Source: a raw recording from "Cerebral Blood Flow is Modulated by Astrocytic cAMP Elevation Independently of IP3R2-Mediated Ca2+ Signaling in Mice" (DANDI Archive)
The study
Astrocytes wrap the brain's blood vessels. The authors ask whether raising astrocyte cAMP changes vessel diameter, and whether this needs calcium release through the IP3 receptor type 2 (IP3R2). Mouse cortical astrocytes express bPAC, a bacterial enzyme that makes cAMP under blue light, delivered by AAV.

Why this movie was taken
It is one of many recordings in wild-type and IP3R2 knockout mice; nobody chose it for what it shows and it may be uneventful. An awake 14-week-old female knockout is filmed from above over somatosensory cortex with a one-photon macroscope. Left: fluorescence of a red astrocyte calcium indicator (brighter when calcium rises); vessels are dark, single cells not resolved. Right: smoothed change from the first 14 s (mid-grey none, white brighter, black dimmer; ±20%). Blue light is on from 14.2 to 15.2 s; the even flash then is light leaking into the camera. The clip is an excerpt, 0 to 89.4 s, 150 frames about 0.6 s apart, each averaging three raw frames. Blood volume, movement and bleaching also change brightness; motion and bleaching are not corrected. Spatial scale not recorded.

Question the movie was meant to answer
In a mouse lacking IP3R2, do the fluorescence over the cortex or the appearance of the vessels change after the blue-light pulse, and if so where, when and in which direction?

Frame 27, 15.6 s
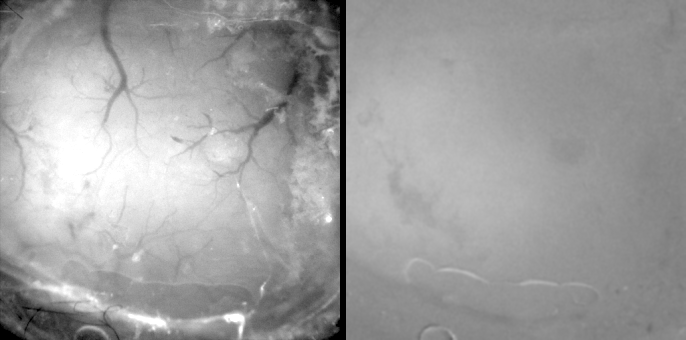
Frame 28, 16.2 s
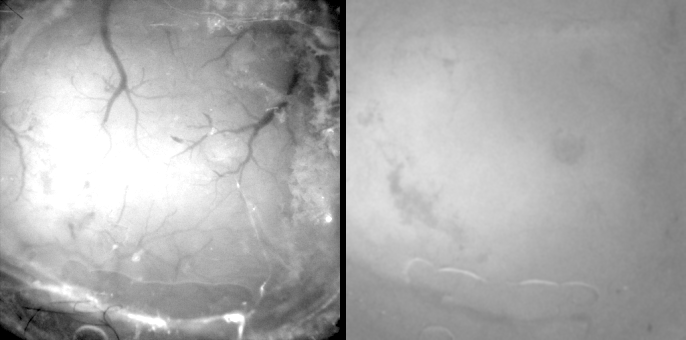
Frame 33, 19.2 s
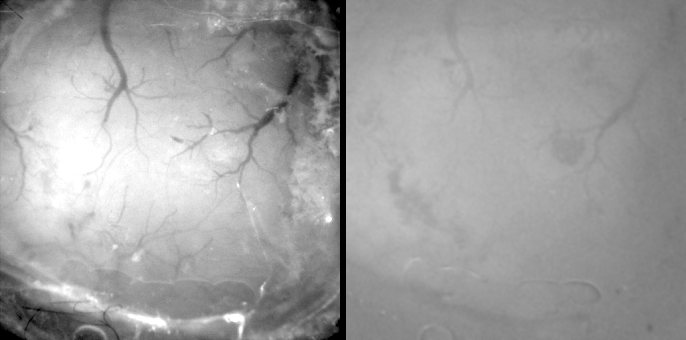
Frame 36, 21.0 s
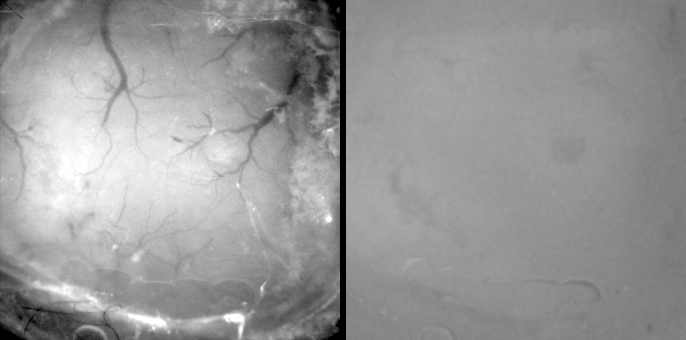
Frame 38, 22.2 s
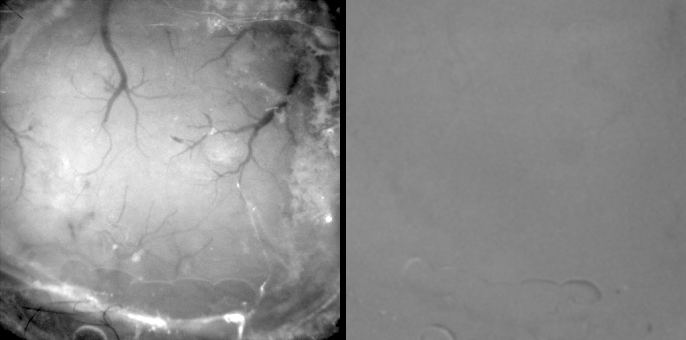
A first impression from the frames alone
Brief vessel darkening begins as the indicator signal falls, then ends within about three seconds. Seen: both trunks become dark continuous trees against the tissue at about 18-19.2 s and are gone by 20.4 s. Near the peak at 17.4 s no comparable dark trunk stands out, so a simple mismatch between unlabelled vessels and bright tissue explains the timing poorly. Inference: a short gain in pial blood follows the astrocyte signal without IP3R2, and part of the tissue's fall may be haemoglobin absorption. Flash-evoked arousal or a direct light effect on arterioles could produce the same thing. Contrast is relative to tissue and no width change is visible.

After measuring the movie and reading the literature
Brain vessels briefly darken after a light pulse
About four seconds after a one-second blue flash, the large surface vessels of the mouse brain look slightly darker against the tissue for two to three seconds in five of five recordings, normal mouse included, probably an ordinary blood response whose trigger these films cannot identify.

What cannot be tested comes first. There is no bPAC-free mouse under the same light, no second wavelength, no focus measure and no way to tell arteries from veins. The cause of this event is therefore untested.

What is seen is solid but small. In the main knockout recording the ratio of trunk to neighbouring tissue falls by 1.7% at 18.6 s in both trees and is within 0.25% of baseline by 20.4 s, against a scatter of 0.28%. No other analysed frame is as low and off-vessel masks show nothing like it. The trunks stay above their own baseline brightness: they are dark only relative to tissue. Darkening starts at about the tissue peak, 17.4 s.

The first reader proposed a refutation: that unlabelled vessels against glowing tissue suffice. A fixed mixture leaves a negative residual in 11 of 11 trunks across five recordings, so that simple account fails. More complex optical mixing remains possible.

The event repeats. In 5 of 5 pulse recordings from four animals, one wild type, the lowest ratio of the whole clip falls between 18.0 and 19.2 s. The four other movies jointly give P about 1e-5, but singly only 0.017 to 0.042. In three of them faster falls occur elsewhere. Nothing here is peculiar to the knockout.

Vessel contrast deepened in 10 of 10 trunks while half-width barely changed in the eight usable ones. I first took this as evidence against dilation. A model shows it is not: about 6% widening gives the observed 10% deepening and may move the blurred half-width by under 1%. Ordinary dilation therefore fits, as does lower oxygenation. A gain in pial blood, as the first reader wrote, is plausible, not shown.

The trigger is open. In the same kind of set-up, awake mice without the opsin dilated arterioles when the cortex was lit, and blue light can relax arterioles directly. Against plain arousal, the same mouse's five startle events gave vessel brightening about 4 s later and no consistent darkening, although the response was tenfold smaller and 2 s averaging could hide a short dip.

Averaging three raw frames blurs timing to about 0.6 s and cannot place a vessel-shaped dip at one moment in five movies. The right panel's smoothing and baseline did not create it, since the unsmoothed left panel shows the deepening. The excerpt holds one pulse, so within-session repetition is unknown.

The source paper could not be opened; its title already claims cAMP-driven flow change independent of IP3R2. What remains is a new instance of a known light-evoked vessel response, and a caution that haemoglobin absorption may change during the decay of this calcium signal.

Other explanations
1. Unlabelled vessels against bright tissue (fixed mixture): fails in 11 of 11 trunks. A more complex optical mixture, such as depth-dependent calcium timing, is not excluded: about 8%. Two-regressor coefficients are unstable in 111 and wild type.
2. Motion or focus: sideways shift negligible in 101, 103, 111; 084 moved about 2 px at the pulse; focus unmeasured. About 4%.
3. Arousal or startle: the same lab saw arteriole dilation after blue LED in mice without the opsin. Against a simple version: startle gave brightening about 4 s later (+0.21 +/- 0.04%, +0.13 +/- 0.02%, 5 of 5 events in both trunks) and little darkening (-0.07 +/- 0.03% in one trunk, none in the other). But the tissue response is tenfold smaller, 2 s averaging could dilute a 2-3 s dip, event times are inferred from 60 s spacing, and the state is not recorded as awake.
4. Direct photodilation: known for focal blue light; power here unknown.
5. bPAC/cAMP dilation: compatible, no light-only control.
6. Spontaneous vasomotion: could alone explain 103, 111 or wild type singly, but not the shared timing.
7. Ordinary vessel/tissue coupling: spontaneous flank rises precede a lower ratio by 1.2-1.8 s (r -0.39, -0.36 in 101). A filter trained on that predicts +0.2 and +0.6, observed -1.7 in main. In wild type it predicts a fall larger than seen, so the test is inconclusive there; it extrapolates everywhere.

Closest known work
Nearest: PMC10487464 (opened). Same lab's lineage of method: awake, thinned skull, macroscope with 560/40 nm excitation, blue LED. Arterioles dilated within 10 s in opsin mice (14.5%) and controls (17.9%), ascribed to seeing the light. Differs: plasma label, 3 s light, measured widening, no bPAC. Left as new: only the short dark phase seen as absorption in an astrocyte calcium channel, and its timing.
PMC5290324 (opened): blue light dilates arterioles in naive mice, vein diameter unaffected; focal fibre, blocked by isoflurane.
PMC4468581 (opened): astrocyte ChR2 raises flow, onset 0.7 s; anaesthetised, channel not cAMP.
PMC11931294 (opened): locomotion first lowers haemoglobin in large draining veins, then regional rise; opposite first sign.
PMC3681769 (opened): flow responses preserved in IP3R2 knockouts; basal forebrain or whisker stimulation.
PMC11177117 (opened): haemoglobin modulates fluorescence; images it alongside a red calcium indicator.

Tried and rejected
A first automatic mask included bright edges and unregistered 084; replaced by registered trunk boxes. Width from the smoothed map suggested slight narrowing in 101; redone on the unsmoothed left panel. 084's half-width rose 3.4 and 6.6% but jumped with its 2 px movement, so it is not interpretable. In 111's left box 3563 saturated pixels were excluded. My earlier reading that unchanged width argues against simple dilation was tested with a blurred-cylinder model and withdrawn. The linear filter extrapolates and does not settle the coupling question. Arteries and veins were not sorted: orientation and scale are unrecorded.

